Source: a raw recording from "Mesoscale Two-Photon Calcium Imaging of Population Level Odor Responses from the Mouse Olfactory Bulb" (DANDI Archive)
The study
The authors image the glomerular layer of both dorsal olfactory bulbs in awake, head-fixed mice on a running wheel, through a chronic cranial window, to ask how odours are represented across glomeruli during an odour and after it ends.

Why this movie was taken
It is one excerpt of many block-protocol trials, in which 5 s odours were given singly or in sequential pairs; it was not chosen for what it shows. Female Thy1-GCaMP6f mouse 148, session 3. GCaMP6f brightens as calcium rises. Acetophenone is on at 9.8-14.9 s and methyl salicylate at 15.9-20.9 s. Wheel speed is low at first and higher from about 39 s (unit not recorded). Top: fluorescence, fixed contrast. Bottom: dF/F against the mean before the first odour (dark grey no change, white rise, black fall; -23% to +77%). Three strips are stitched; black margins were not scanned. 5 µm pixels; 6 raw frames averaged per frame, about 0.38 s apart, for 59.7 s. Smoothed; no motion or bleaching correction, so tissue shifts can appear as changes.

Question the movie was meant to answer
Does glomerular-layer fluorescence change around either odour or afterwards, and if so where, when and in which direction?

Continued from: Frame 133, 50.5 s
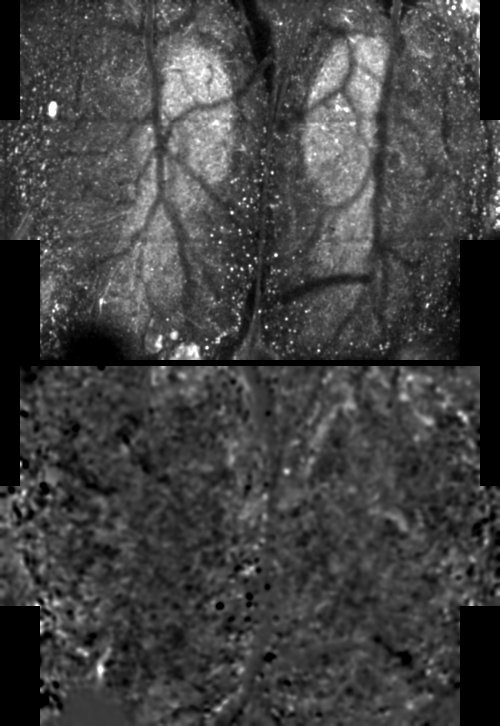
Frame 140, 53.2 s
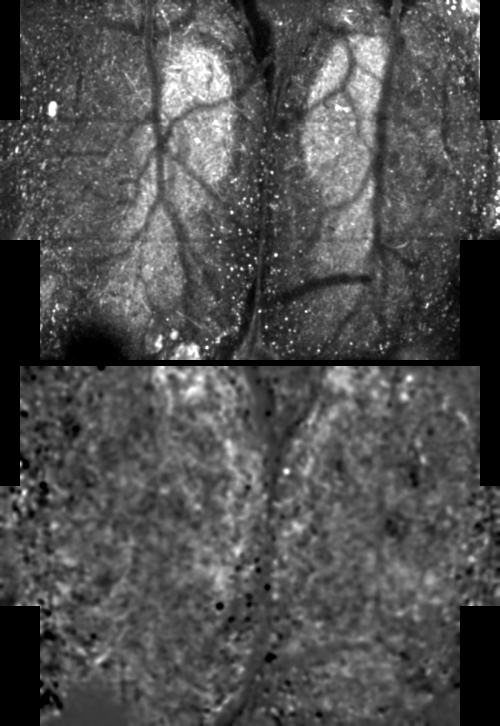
The bulbs pass through several short, differently placed episodes before a broad, weak rise spreads across both by 53.2 s. The inner borders of the medial neuropil brighten together at 50.9-51.3 s, with a patch beside the left bulb's border, then weaken by 52.1 s.

A compact lateral left patch flares for one frame at 51.7 s. A roughly glomerulus-sized site on the left bulb's posterior medial side flares at 52.4 s and drops sharply by 52.8 s, as acetophenone's lateral right site brightens weakly. Their sequence, while much of the surrounding tissue stays near baseline, favours brief local output-neuron activity. The posterior left process dims, re-brightens at 51.3 s and is gone by 52.4 s, another separate burst.

The final rise includes both bulbs' anterior medial neuropil and could reflect shared drive during running. However, fine fibres sharpen within the left neuropil as the straight process's dark streak lifts, so refocusing is at least as likely. More than 32 s after methyl salicylate, it is unlikely to be an odour response.

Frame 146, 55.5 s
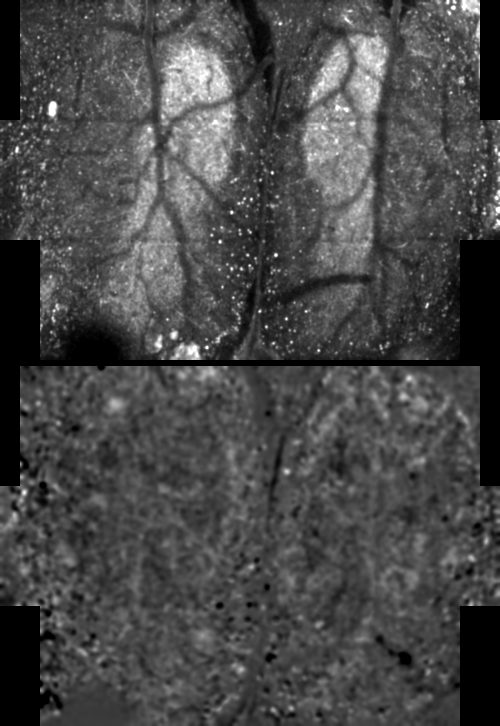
The broad rise narrows into a repeated burst at one site, probably a glomerulus, beside the midline in the left bulb. This compact patch brightens at 53.6 s, peaks at 54.0 s, is gone by 54.7 s, flares again at 55.1 s and is lost by 55.5 s. An anterior left patch peaks separately at 54.0-54.4 s, and lateral right patches fade by 54.4 s. The staggered timing favours local output-neuron activity over one bulb-wide drive. Awake head-fixed mice typically breathe 3-6 times a second (PMC8059884), faster than these frames resolve, so none of these pulses can be tied to a single breath.

The medial neuropil's inner borders fade unevenly and are weak by 55.5 s, as a dark line appears along the midline, pointing to renewed tissue movement. The straight left process's dark streak lifts by 54.7 s as it sharpens in raw fluorescence, whereas the posterior right process turns dark then and darkens further, silent or out of focus. Both bulbs end close to baseline.

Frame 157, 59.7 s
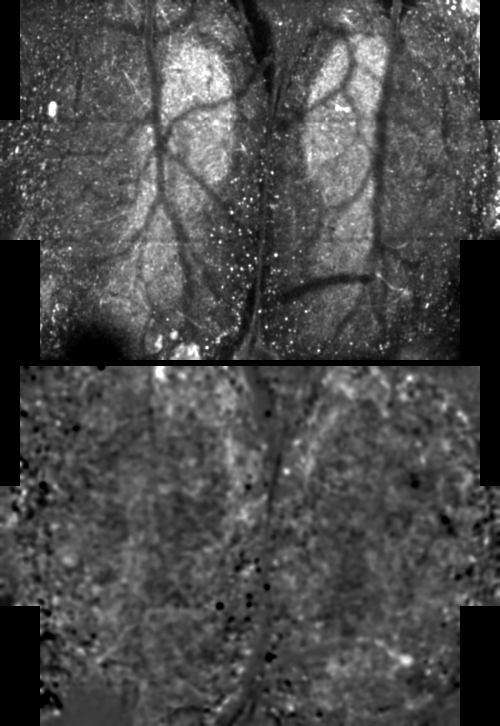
The output-neuron dendrites keep bursting locally to the end, with no glomerular pattern from either odour re-established. The lateral right cluster at 56.3 s, which weakens, returns at 57.8-58.2 s and is gone by 58.9 s, lies at acetophenone's strong lateral right site. It is the one odour-driven glomerulus that keeps reappearing, at less than half its odour response, while others driven by acetophenone stay quiet. Spontaneous activity or running-related drive explains this as well as a delayed response.

At 56.6 s several compact patches and tailed structures in both lateral bulbs brighten together for a single frame, a third joint episode after those at 30.2 and 49.8 s, with one lateral left patch common to all three. The tissue moves slightly in the same frames, so shared drive and refocusing cannot be separated. A lateral left patch flares alone at 57.4 s, and the left bulb dips as the midline puncta shift at 57.0-57.4 s.

The straight left process is dark at 57.0-57.4 s, then sharp in raw fluorescence at 58.2-58.9 s while its dF/F is only slightly above baseline. The posterior right process, dark again at 57.0 s, bursts by 59.7 s with its thin tail, arguing against lasting inhibition there.

The anterior medial neuropil brightens again at 59.7 s, from arousal or depth change. Overall, this trial shows excitation and medial suppression during both odours, much stronger for acetophenone, and one front left glomerulus active for about five seconds after the second odour, but no widespread long after-response.

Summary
Receptor-specific sensory axons excite mitral and tufted dendrites within glomeruli, while local interneurons limit that excitation. Before odour, the bulbs show scattered activity and field-wide swings of a few per cent. Acetophenone recruits compact, probably glomerular sites in both bulbs, starting at 10.0 s, and by 10.3 s the strongest have at least doubled in brightness while the bright medial neuropil falls by about 14%. Some sites stay high to the end of the odour; others decline to less than half. Most of the pattern collapses by 15.3 s, and both bulbs rise slightly above baseline at 15.7-16.1 s. Methyl salicylate engages a different but overlapping set from 16.1 s, including a strong posterior medial left site, with medial suppression only about a third as deep. Most of this response is gone by 21.4 s, but one front left glomerulus, driven earlier by acetophenone, is active from 21.4 to 26.0 s. Tissue shifts from 27.6 s and stays displaced. Later activity comes in brief local bursts and joint episodes at 30.2, 49.8 and 56.6 s. Refocusing contributes to many late changes, so they cannot all be read as calcium.

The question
Yes around both odours, and partly afterwards. During: compact sites rise in both bulbs (10.0-14.9 s and 16.1-20.9 s), while the medial neuropil falls by 11-13% on average for acetophenone and about 4% for methyl salicylate. At offset: most rises end within about half a second to a second, and the medial fall reverses to a few per cent above baseline at 15.7-16.1 s, within the range of pre-odour swings. Afterwards: a front left glomerulus rises by 20-40% from 21.4 to 26.0 s with no measurable tissue shift, a candidate delayed response. Acetophenone's lateral right site and two lateral left ones sit about 20% below baseline during methyl salicylate; the lateral right one recovers by 23.7 s and one lateral left site only after about 26.4 s. Inhibition by the second odour and an after-effect of the first cannot be separated, because the odours are one second apart. The lateral right site brightens again in brief episodes from 36.0 to 58.2 s, but at less than half its odour response and without the rest of the pattern. I saw no widespread long after-response; one uncorrected trial cannot exclude one.

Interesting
1. The medial neuropil falls within 0.4 s of acetophenone's onset and recovers within 0.4 s of its end. The steadiness of nearby puncta at onset argues against movement. A second session of this mouse showed smaller falls (3-6%) to both odours, but a different mouse given eugenol showed a rise, so this is not general. It could be inhibition of ongoing output-neuron activity or reduced sensory drive, as suppressed output-cell signals in other mice usually had reduced glutamate input (PMC8059884). I am confident of the fall, not its cause. Testing needs motion-corrected repeats, blank trials, glutamate imaging and interneuron silencing.

2. Two fine processes burst repeatedly but relate differently to odour. The straight left one (1.9, 9.2-10.3, 30.2 and 40.2-40.6 s) ignores odour timing. The tailed posterior right one (6.9, 15.7, 21.8, 29.1-30.2, 49.8 and 59.7 s) stays dark through acetophenone and bursts within a second after each odour ends, which could be release from suppression. With so many other bursts, chance is not excluded. They could be dendrites of bursting tufted cells. Repeated trials, cell tracing and synaptic blockade would help.

3. Lateral sites in both bulbs brighten together at 30.2, 49.8 and 56.6 s, including one lateral left patch each time, then mostly fade within a second or two. Shared sniffing or arousal drive is possible, but confidence is low because small shifts of the tissue accompany the later episodes. Record respiration and pupil with axial tracking, then block the nostrils or neuromodulators.

